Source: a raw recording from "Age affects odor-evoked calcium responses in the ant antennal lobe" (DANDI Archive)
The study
The authors image calcium in the antennal lobe of living clonal raider ants (Ooceraea biroi) to ask whether odour coding differs between young, nurse-like ants (about two weeks old) and older, forager-like ants (about two months old). Ants receive five general odorants, two alarm pheromones or paraffin oil solvent.

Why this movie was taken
It is one of many trials across ants, odours and concentrations, not chosen for what it shows. A 61-day-old worker receives 48% propionic acid, a general odorant, triggered from 2.4 to 7.4 s. GCaMP6s (brighter when calcium rises) is in Orco-positive olfactory sensory neurons, whose axons end in the glomeruli. Right antennal lobe; up is lateral, right is anterior, though the picture may be rotated or mirrored. Top row: mean of 4 planes 25-70 µm deep; bottom row: mean of 4 planes 85-130 µm deep; glomeruli outside these planes are missed. Left: fluorescence, contrast set per row. Right: dF/F against the first 3 volumes (dark grey none, brighter a rise, black a fall). 40 volumes, 1.21 s apart, 0-47.18 s; 0.385 µm per pixel. Planes are aligned in x and y only: depth shifts can cause flicker or mottling, and bleaching is uncorrected.

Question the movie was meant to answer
Does calcium in the sensory axons change around the propionic acid stimulus, and if so where, when and for how long?

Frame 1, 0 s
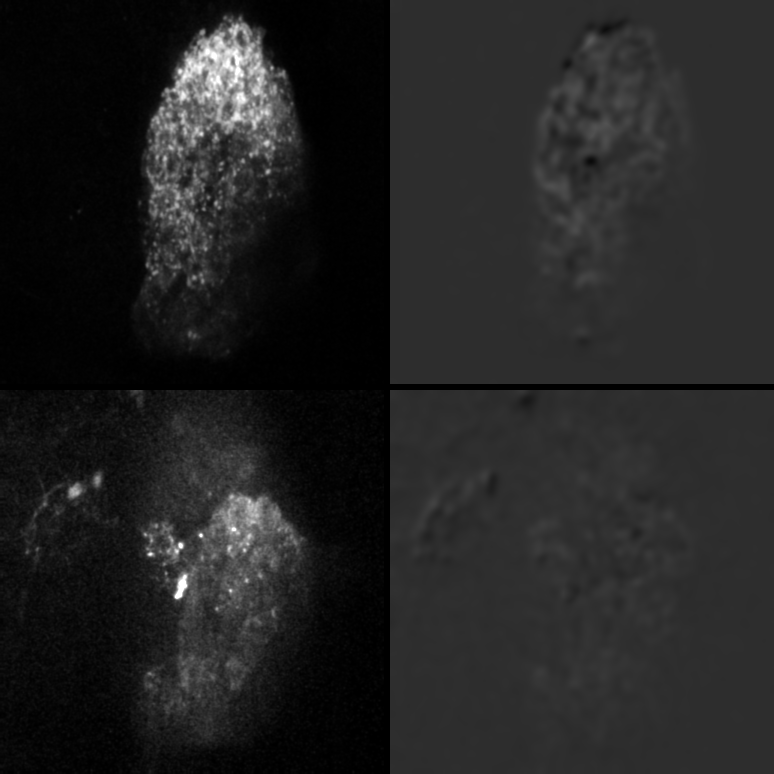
The antennal lobe is the ant's first odour-processing centre, and the labelled parts here are the axon endings of Orco-positive sensory neurons arriving from the antenna. In insects generally, an odorant opens receptor-Orco channels in the antenna, spikes travel down the axons, and calcium enters the terminals and triggers transmitter release onto projection neurons and local interneurons. Neurons sharing a receptor usually converge on one glomerulus, so an odour's identity is largely carried by which glomeruli light up. The propionic acid puff will test which terminals in this older worker are recruited. Acids are often detected by ionotropic receptors in other insects, so part of any response could run through neurons without GCaMP6s.

For now the axons are at rest, before the odour. Resting GCaMP6s fluorescence outlines a dense, granular mesh of terminals, strongest toward the lateral end of the superficial lobe. The deeper neuropil is dimmer, with a small separate cluster, scattered bright spots and a thin, branched process beside it, whose identity is uncertain. Brightness here reflects expression and axon density as well as calcium. No glomerulus stands out in dF/F; the faint superficial mottling probably comes from slight movement, and this volume is itself part of the baseline.

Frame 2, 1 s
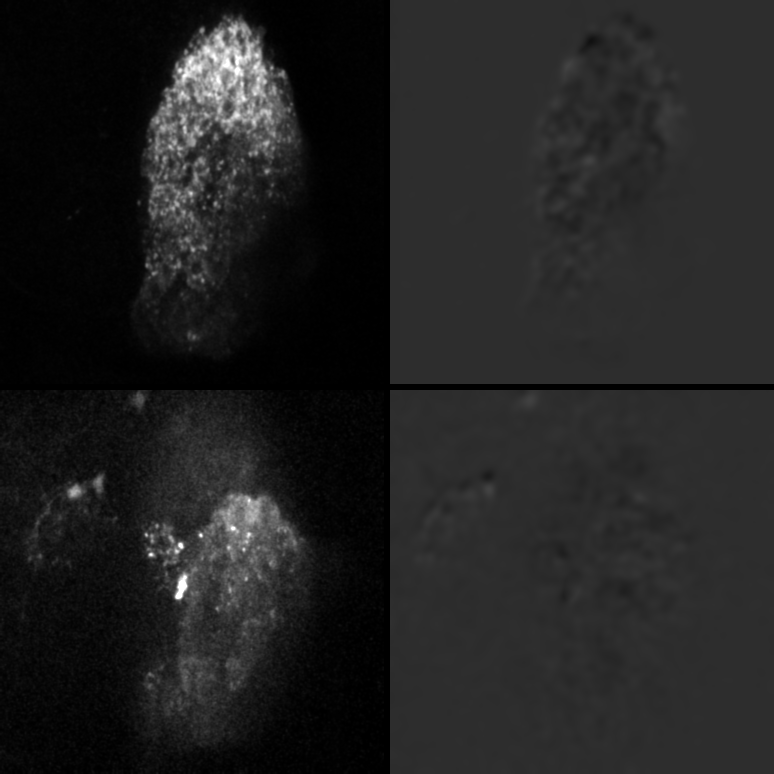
The sensory axons are still at rest, with about a second to go before the odour is triggered, and no glomerulus has raised its calcium. The superficial terminals keep the same granular pattern, and their faint dF/F mottling has weakened and rearranged rather than persisting in glomerulus-sized patches. That supports small tissue movement over spontaneous firing, although low-level ongoing spikes, common in insect olfactory neurons, could hide beneath it. In the deep planes, a small labelled body beyond the lateral end of the lobe and the branched process change slightly, probably because they shift relative to the imaged planes. This flicker sets the floor that any propionic acid response must exceed.

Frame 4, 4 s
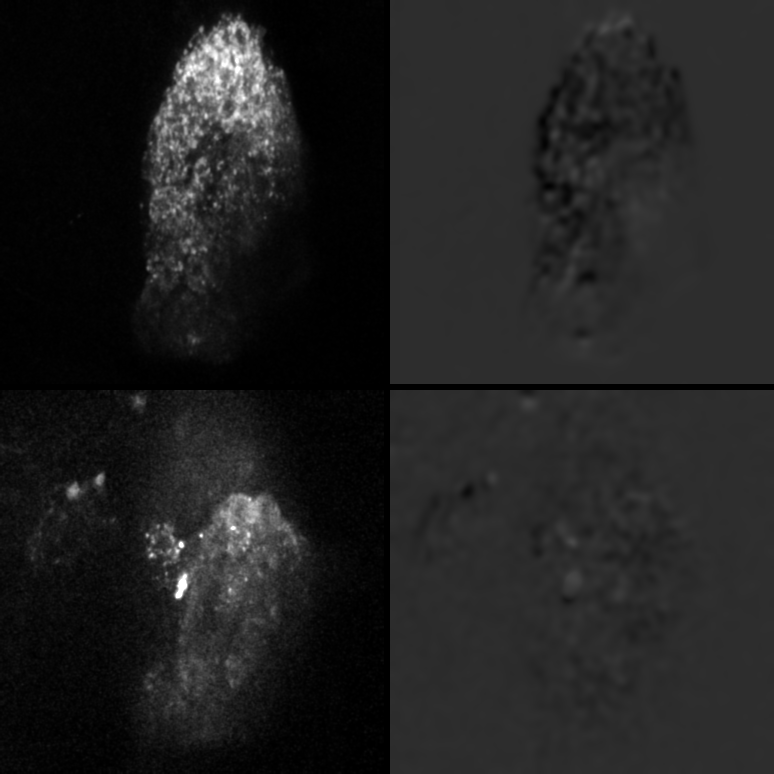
No clear propionic acid response has reached the terminals in these planes, about 1.2 s after the trigger. GCaMP6s in the superficial lobe dims in a fine, patchy pattern, strongest along its posterior edge, but this began in the volume taken at the trigger itself, too early for odour to travel, bind receptors and raise axonal calcium. Light rims appear at the lateral tip and beside a small medial spot that is dark on its other side, so the lobe is probably shifting or deforming slightly, perhaps in depth, with some bleaching possible. True inhibition of the axons would more likely dim whole glomeruli after the odour arrived.

In the deep planes, a new small rise sits on the very bright body beside the lobe, with a dark patch next to it, again more like displacement than firing. A faint, smooth rise in the anterior superficial neuropil also predates the odour. Delivery delay and GCaMP6s's slow rise could still hide an early response.

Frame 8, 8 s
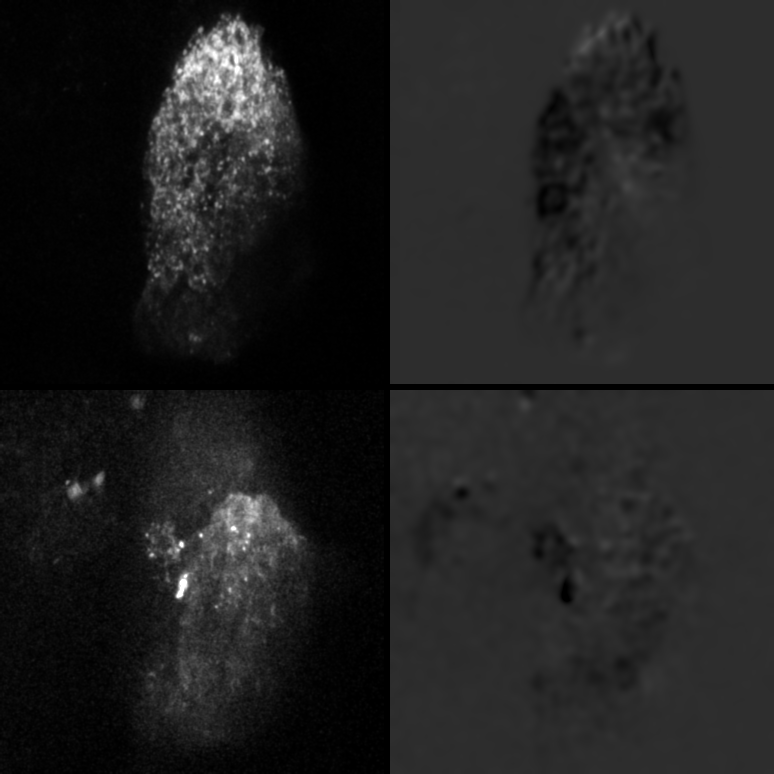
The first change that looks tied to propionic acid is a loss of calcium signal rather than a gain. Late in the pulse, at about 7 s, a rounded patch of terminals near the posterior edge, about 10 µm across and so glomerulus-sized, darkens and stays dark about a second after the pulse, now roughly 20% below rest while the lobe as a whole is about 7% below. Another trial of this ant with the same acid loses fluorescence in the same posterior place by this time, and a solvent trial does not. In a second ant whose lobe barely moved, posterior and anterior terminals dim under propionic acid with their granules still in place. Odour-evoked inhibition of these axons is therefore plausible; in flies, inhibitory odours can lower a receptor's constitutive activity (PMC5676773). Here the granules inside the patch also lose definition and the deep cluster and bright body dim, so some of the loss probably comes from displacement.

No strong excitation appears, although a brisk response should have emerged even through GCaMP6s's slow kinetics. The faint anterior superficial rise, patchy and only 5-15%, is the one weak candidate: the repeat acid trial shows it at 6-10 s too, but a trace of it predates the odour. Ionotropic-receptor neurons could be carrying more of the signal unlabelled, though that is a guess.

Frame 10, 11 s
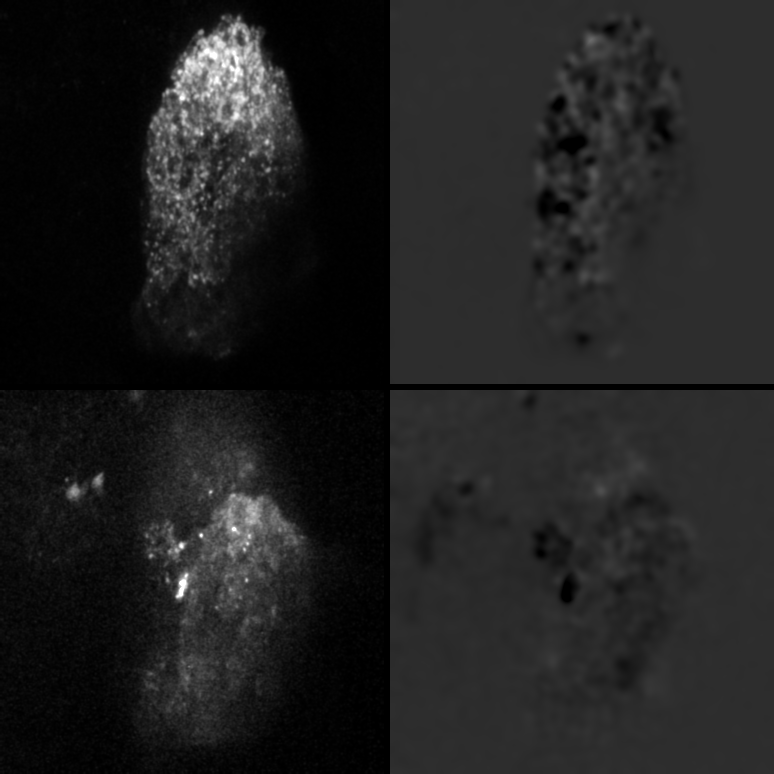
The posterior axons keep losing calcium signal after the propionic acid pulse has ended, while the rest of the superficial lobe returns almost to rest. Nearly 4 s after the pulse, the posterior terminals sit about 27-32% below rest against about 3% for the whole lobe, so general bleaching or a lobe-wide drop cannot explain them. The rounded patch does break into compact dark blots, with another lateral to it by 10 s, and fine light-and-dark grain spreads as terminals between them regain brightness. That regrouping happens in one step between 8 and 10 s, when medial and posterior terminals also slide by less than a micrometre. Movement therefore probably reshapes a loss that inhibition may have started; a repeat acid trial in this ant keeps losing fluorescence at the same sites, whereas the solvent trial does not.

No strong excitatory response appears, at odour offset or before it. The weak anterior rise has largely faded by now, as a small transient would. The medial spot dims too, and deeper, a faint rise borders the lateral tip while the bright body dims, partly recovers and dims again, all more like tissue slipping in depth.

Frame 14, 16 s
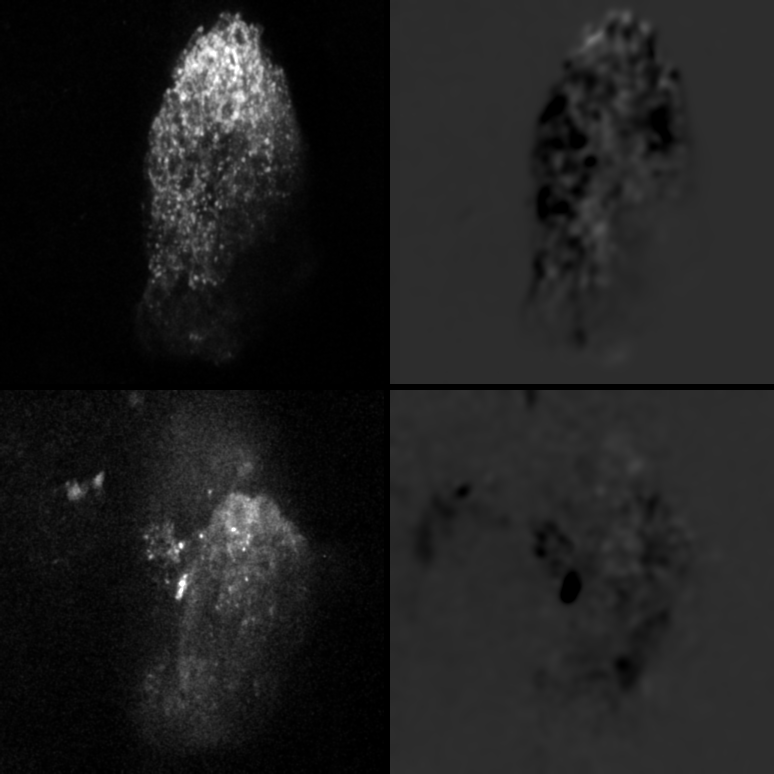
The posterior axons stay dim without recovering more than 8 s after the propionic acid pulse ended, and a second group near the anterior edge joins them. The main posterior loss holds at about a quarter below rest from 11 to 16 s, with its dark areas broadening and beginning to join, while the anterior patch falls from about 19% to 27% below. The timing does not rule out the odour: in another ant given the same acid, whose lobe hardly moved, matching posterior and anterior terminals also went on dimming for several seconds after the pulse, with their granules still in place. Prolonged inhibition, or acid lingering around the antenna, is therefore plausible; in flies, acetic acid causes strong antennal inhibition without a calcium rise in Orco neurons (PMC6957311).

Tissue movement still blurs the reading here. The posterior granules no longer match their resting pattern, medial terminals near them have slid by up to about 0.8 µm, a light rim persists at the lateral tip and the dark area over the deep bright body enlarges. The midline stays near or slightly above baseline. A small medial spot brightens at 15 s, and holds about 20% above rest at 16 s. No strong excitatory response appears.

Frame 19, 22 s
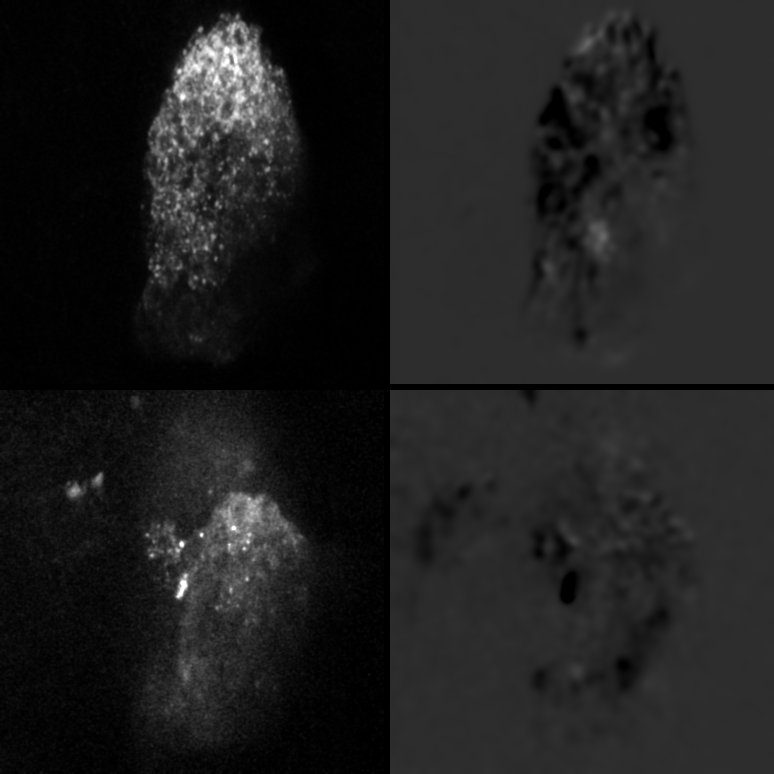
A compact patch of sensory terminals in the superficial lobe, medial to the posterior dark blots and beside the sparsely labelled region, brightens gradually, but it probably reports terminals sliding into view rather than firing. It grows out of the small medial spot seen at 15 s, about 20% above rest, reaches about 50% by 21 s and softens slightly by 22 s. Its roughly glomerular size and persistence would fit axons sharing one receptor. However, it begins about 7 s after propionic acid ended, and over the same seconds the neighbouring medial terminals lie displaced by about 0.8 µm and their granular pattern changes. The same patch, with the same displacement, appears in another acid trial of this ant and not in its solvent trial; that makes acid-triggered movement a possible cause, though a late calcium rise is not excluded.

At 22 s both depths change together: the posterior blots are reshaped, some terminals within them recover, the dark area over the deep bright body narrows, and new dark spots appear in the medial deep neuropil. That joint step fits tissue movement better than receptor-specific signalling.

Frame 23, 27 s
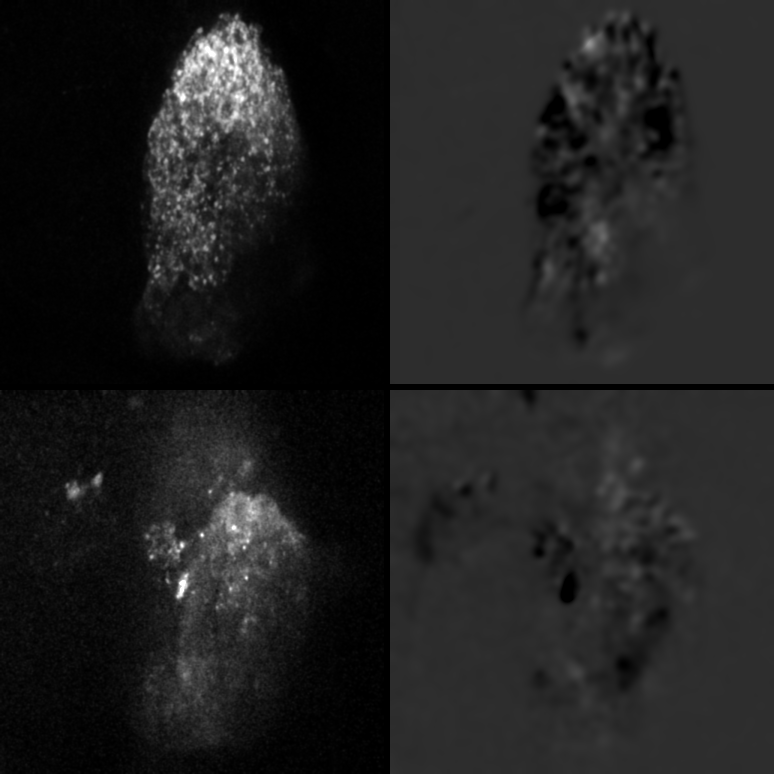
The late bright patch in the medial superficial lobe holds nearly steady instead of decaying, so its axons are either firing persistently or, more likely, have shifted in depth to leave more labelled terminals in the imaged planes. It stays compact from 22 to 27 s, and from 24 s a few granules brighten along its medial side. After a brief burst, GCaMP6s should have faded noticeably over these 5 s. Sustained activity in one glomerulus remains possible, but nothing ties it to propionic acid, which ended almost 20 s ago.

The deep planes favour movement. A granular rise grows over the lateral and anterior neuropil, mainly from 24-25 s, and small labelled granules appear just beyond its lateral tip by 27 s. Dark spots remain mixed in, with no clear glomerular outline. Superficially, the dark streak lateral to the patch breaks up while the two edge losses persist, as expected if the lobe settles into a displaced position.

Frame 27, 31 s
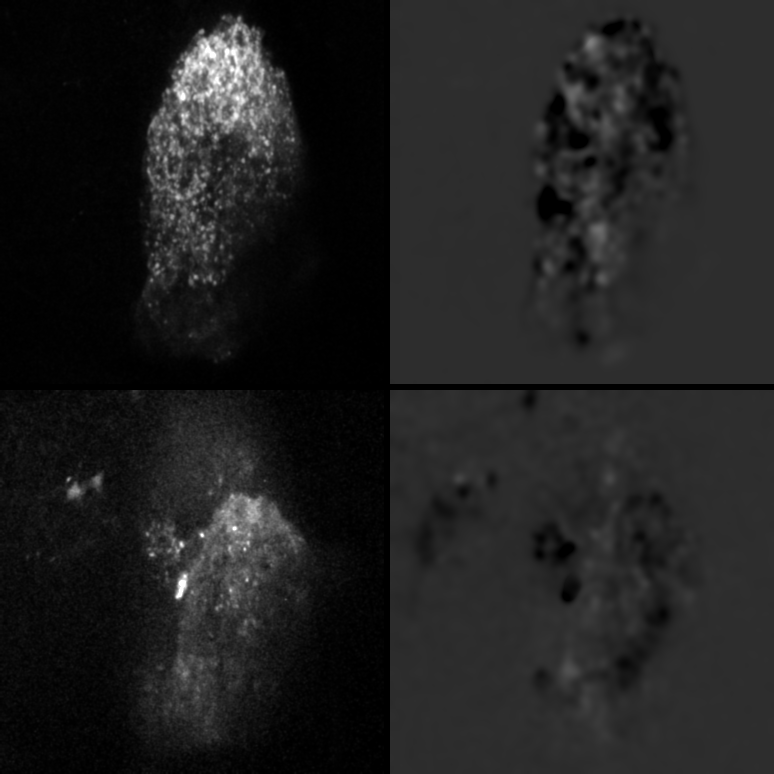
The Orco-positive axons still show no receptor-specific calcium response, and the deep granular rise now looks like displaced tissue rather than firing. That rise, over the lateral and anterior neuropil, holds through 28 s, largely vanishes by 29 s and gives way to slight dimming by 31 s. GCaMP6s decay could explain a return to baseline, but not readily the fall below it. The dark area over the bright body beside the lobe also shrinks at 29 s, while the neighbouring small cluster darkens by 31 s, so both depths of tissue are probably slipping again.

At 31 s the superficial terminals rearrange within one volume: some along the posterior edge regain brightness while dark blots form at the lateral tip and lateral to the medial patch's posterior side. The medial bright patch survives both steps, only slightly altered, about 10 s after it was clearest. Tonic firing there is not excluded, but nothing links it to propionic acid. My earlier suggestion that the lobe was settling into a displaced position was premature.

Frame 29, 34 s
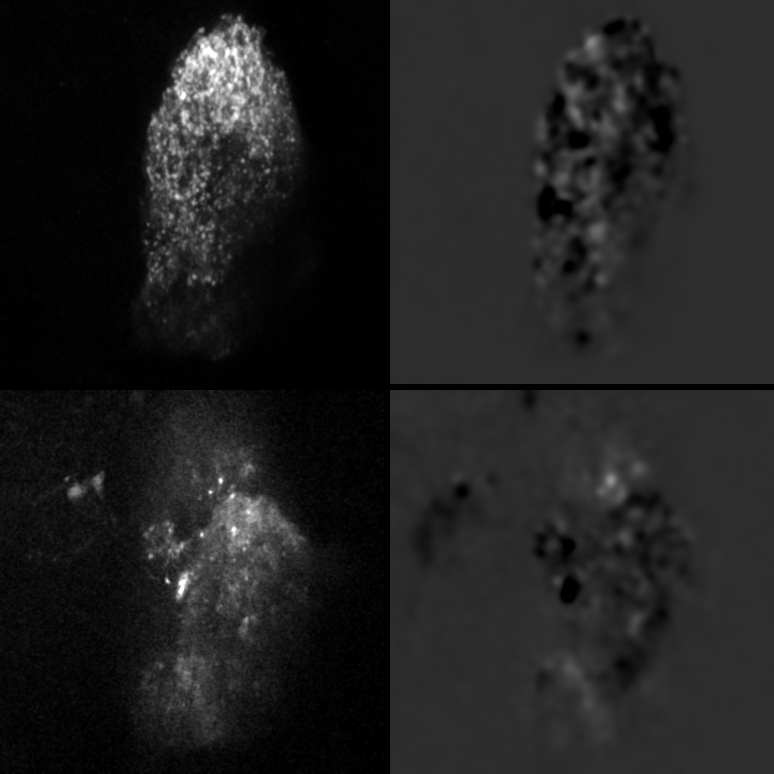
The superficial sensory terminals switch between two fluorescence patterns, best explained by the lobe moving back and forth in depth rather than by axons firing and falling silent. At 33 s the dark blots at the lateral tip and posterior edge fade; by 34 s they return in nearly the same places and shapes as at 31 s. Calcium signalling would be unlikely to redraw such a detailed pattern, whereas tissue returning to the same depth would.

The medial bright patch is clear at 33 s but smaller and weaker by 34 s, as the blots return. Decaying calcium could contribute, but this coupling strengthens the displacement reading.

In the deep planes, a granular rise grows from 31 to 34 s just beyond the lateral tip, where discrete labelled granules come into view, as some did at 27 s. The adjoining neuropil darkens and the bright body dims, so terminals have probably moved into these planes. Nothing here suggests a delayed propionic acid response.

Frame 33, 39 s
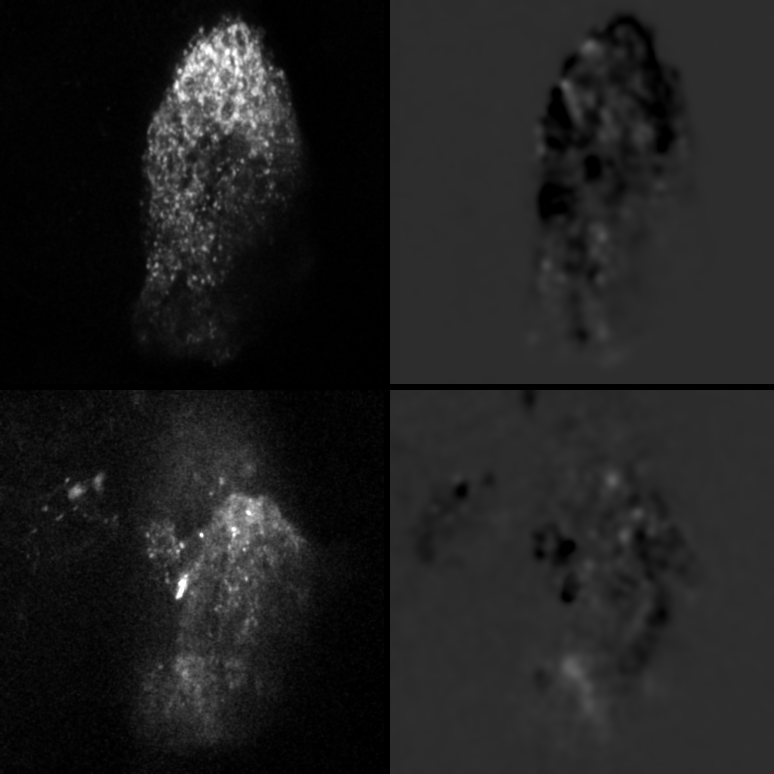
The sensory terminals hold one fluorescence pattern through 38 s, then abruptly show another, most simply because the lobe slips to a new depth; this is the largest single-volume change of the trial so far. Between 34 and 38 s the superficial blots weaken a little at 36 s and return in nearly the same shapes by 38 s, which again favours tissue shuttling over renewed silencing of the same axons.

By 39 s, GCaMP6s loss forms a continuous rim around the lateral tip, while the detailed light-and-dark grain inside fades and the granules across the lobe lie close to their resting layout again. The main posterior group is still about 30% below rest even so, roughly twice the deficit of nearby terminals. Quieter axons explain that remainder more easily than displacement does. The rim itself would fit a curved lobe whose outline shifts within the imaged planes. The medial bright patch weakens in the same step, further undermining sustained firing there. In the deep planes, granules beyond the lateral tip largely disappear and the process beside the lobe looks more beaded.

A streak in the medial deep neuropil persists and is slightly stronger at 39 s. Slow local activity is possible, but about 32 s after propionic acid ended, displacement is likelier.

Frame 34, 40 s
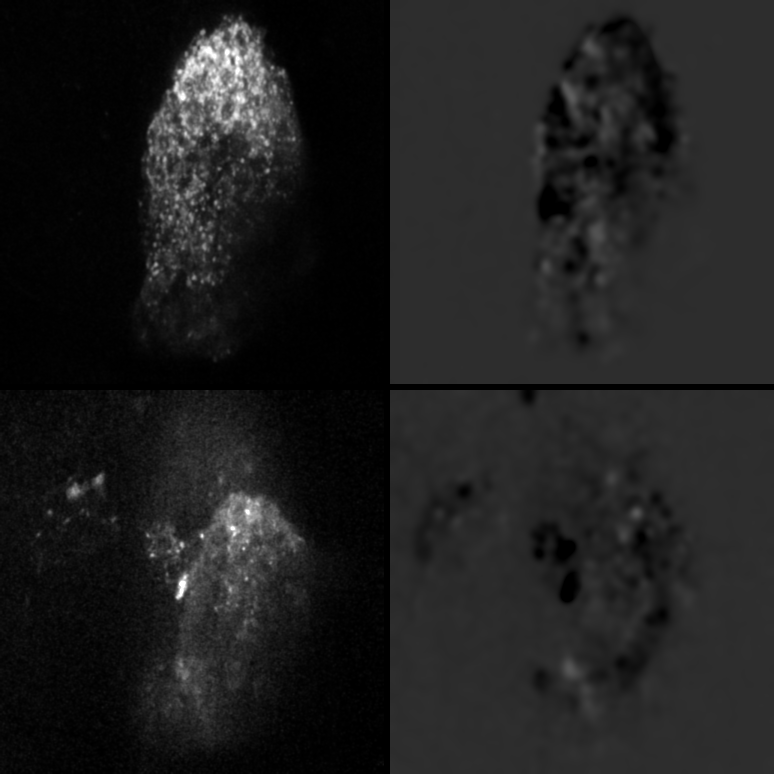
The deep part of the lobe shifts within a single volume while the superficial terminals change little, and the Orco-positive axons still show no receptor-specific calcium rise about 33 s after propionic acid ended. The superficial pattern is mostly that of 39 s: the rim of loss at the lateral tip becomes less continuous, a little light-and-dark grain returns, and the main posterior group of axons stays more than a third below rest.

In the deep planes, the medial streak shrinks to well under half its previous rise while the bright body beside the lobe darkens, granules beyond the lateral tip fade further and small dark spots multiply along the anterior margin. Falling calcium could dim the streak this quickly, but it would not explain simultaneous changes in these separate structures. The streak is therefore weaker evidence for slow local activity than it seemed at 39 s, and probably reflects labelled terminals moving through the imaged planes.

